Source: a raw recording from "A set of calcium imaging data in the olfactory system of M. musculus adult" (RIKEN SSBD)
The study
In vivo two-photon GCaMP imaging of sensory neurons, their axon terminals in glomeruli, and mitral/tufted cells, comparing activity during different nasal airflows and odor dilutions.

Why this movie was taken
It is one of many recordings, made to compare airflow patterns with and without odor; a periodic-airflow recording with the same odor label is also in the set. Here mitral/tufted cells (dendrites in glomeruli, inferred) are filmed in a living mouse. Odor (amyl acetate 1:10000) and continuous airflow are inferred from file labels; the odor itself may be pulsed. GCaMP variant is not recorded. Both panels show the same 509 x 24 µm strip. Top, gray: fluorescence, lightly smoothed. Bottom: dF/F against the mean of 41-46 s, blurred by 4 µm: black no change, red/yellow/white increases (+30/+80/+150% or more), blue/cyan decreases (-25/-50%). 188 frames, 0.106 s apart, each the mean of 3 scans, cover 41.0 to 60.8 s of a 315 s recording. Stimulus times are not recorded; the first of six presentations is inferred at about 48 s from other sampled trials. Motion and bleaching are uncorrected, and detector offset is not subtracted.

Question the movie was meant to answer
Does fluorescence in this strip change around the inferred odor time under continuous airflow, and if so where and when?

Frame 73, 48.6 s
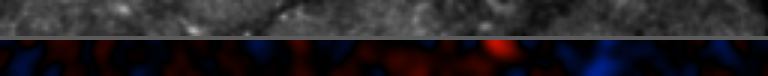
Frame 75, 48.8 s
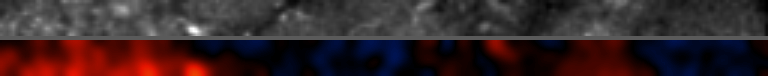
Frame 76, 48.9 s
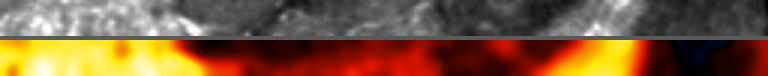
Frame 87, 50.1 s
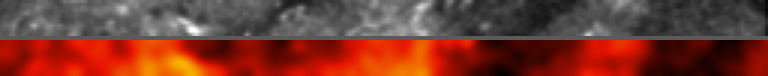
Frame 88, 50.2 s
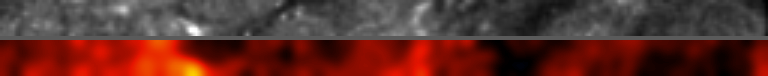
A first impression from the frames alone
Glomerular recruitment is staggered, and the center lags both flanking territories. Seen: the brightest-spot neuropil starts rising near 48.7-48.8 s and the dimmer-half patch jumps by 48.9 s. The center is only about 20% up at 48.9 s and reaches about 100% at 49.2-49.3 s. The center also lags at the second peak, and by 50.0 s it is the strongest of the three. The order (one end, the other half, then the middle) does not run along the strip, so a traveling focus shift or slow scan sweep explains it poorly. Known: onset latencies differ between glomeruli with receptor affinity and inhibition. Inference: a latency code for odor identity survives under continuous flow, where no inhalation front sets the timing.

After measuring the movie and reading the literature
One smell-map patch lags its two neighbors
In one odor presentation under steady airflow, one patch of smell-processing dendrites lit up about a tenth of a second after two other patches, on both of two successive rises; patch-to-patch delays like this are already well known.

What could not be tested comes first. The clip holds one of six presentations, with no stimulus clock, no receptor-axon recording and no drug. Whether the order is stable across presentations, and what causes it, remain open.

Within the clip, the first reader is right that the center is late. It crosses half its peak 109 ms after the brightest-spot end and 95 ms after the dimmer-half patch. On the second rise it trails by 127 and 106 ms. All 36 central blocks are later than all 60 and 24 flank blocks on both rises, though neighboring blocks are not independent. Onset times step at territory borders, as separate glomeruli would give.

A three-step sequence is not secure. The flanks differ by 14 and 21 ms, and the first interval includes zero. All 24 blocks of the dimmer-half patch fall after the bright end's median here, but only 7 of 24 do so on the first periodic rise.

Artefacts do not explain the central lag. Size matching, removing clipped pixels and subtracting flank light leave it in place; frames are not repeated and motion is negligible. Simulated averaging of three scans creates no lag and preserves one of 110 ms. Some results go the other way: weaker blocks of the dimmer-half patch are also somewhat late, and a weak area beside it is as late as the center.

The periodic-airflow movie repeats the direction less firmly: 26 and 71 ms behind the bright end, and 23 ms behind the other flank on the second rise, not distinguishable from zero. There a slower response fits as well as a delay, and slowness alone could give 16-34 ms. The center's rise is about 57% larger in that movie while the flanks change little, a hint from one presentation each.

The reader's inference does not follow. One odor at one dilution cannot show an identity code. All three territories peak twice about 0.6 s apart, and the record says odor may be pulsed; pulses would supply a timing front, though that is inference.

The likeliest explanation is ordinary glomerulus-specific latency. The nearest paper opened shows onsets spread over about 150 ms but confined within each glomerulus; input to mitral/tufted dendrites also differs in onset between glomeruli. What is left is one more instance, under continuous flow. The probable source, Iwata and colleagues 2017, could not be read; a later paper says it found odor-evoked phase shifts lost without mechanical stimuli.

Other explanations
1. Slower indicator or calcium kinetics in C: about 13%. For: in the periodic movie a slow filter fits as well or better (R2 0.984 v 0.977 from L; 0.945 v 0.930 from R), and slow rise alone can mimic 16-34 ms. Against: main-movie lag is about 110 ms, delay fits better (0.965 v 0.932 from L; 0.983 v 0.966 from R), and C dips to about 43% of its peak against 59% for L, unlike a low-pass copy.
2. Smaller responses look later: about 7%. For: weaker R blocks are up to 45 ms later and the weak dim area is late. Against: size-matched blocks keep a gap of about 85-100 ms.
3. Motion, focus, scan sweep, clipping, repeated frames or 3-scan averaging: about 3%. Against: negligible shift, no duplicates, unsaturated pixels agree; simulated 3-scan averaging with interpolation gives 0 ms for no lag and 107-115 ms for a true 110 ms.
4. Out-of-focus light: about 2%. Removing it increases the lag.
Lateral inhibition or airflow-dependent drive are possible causes inside the best explanation, untested.

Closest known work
Nearest: PMC6397951 (opened): glomerulus-specific odor onset latencies, two-photon, about 150 ms spread. Same: onset set by glomerulus. Differs: juxtaglomerular somata, stimulus timed to respiration. Left as new: only this instance in mitral/tufted dendrites under labeled continuous flow, and an airflow-dependent size of lag seen once.
PMC8059884 (opened): glutamate onto mitral/tufted dendrites; onsets differ between glomeruli for one odor (192-451 ms, 10th-90th percentile; awake median range in a field 27 ms). Differs: inhalation-driven.
PMC6597857 (opened): inhalation-linked mitral/tufted latency diversity. Differs: single artificial inhalations.
PMC6768483 (opened): receptor-input timing maps; dorsal timing not predicted by amplitude. Differs: input.
PMC3027679 (opened): continuous flow gives no respiratory LFP rhythm in rats. Differs: electrical.
PMC6325545 (opened): mitral/tufted latency changes modestly with sniff duration.
PMC13116878, PMC12506969, PMC7378796 (opened): cite Iwata 2017.
PMC6674558 (Spors 2006): tried, not in the open collection.

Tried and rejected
Duplicate frames, motion, saturation, size matching, contamination subtraction, 3-scan averaging: none removes the lag. Averaging and interpolation do blur small lags: a true 30 ms reads as 14-47 ms, so periodic rise-1 values are weak. Low-pass model: worse in the main movie, equal or better in the periodic one. Three-step order: not secure; the block count leans to R slightly after L in the main movie but not in periodic rise 1. Baseline rhythm: 77% and 89% of L and R power at 1.5-1.85 Hz in the periodic movie (C only 23%), 2-12% in the continuous one. Excerpt: the clip holds one of six presentations, so consistency could not be tested.

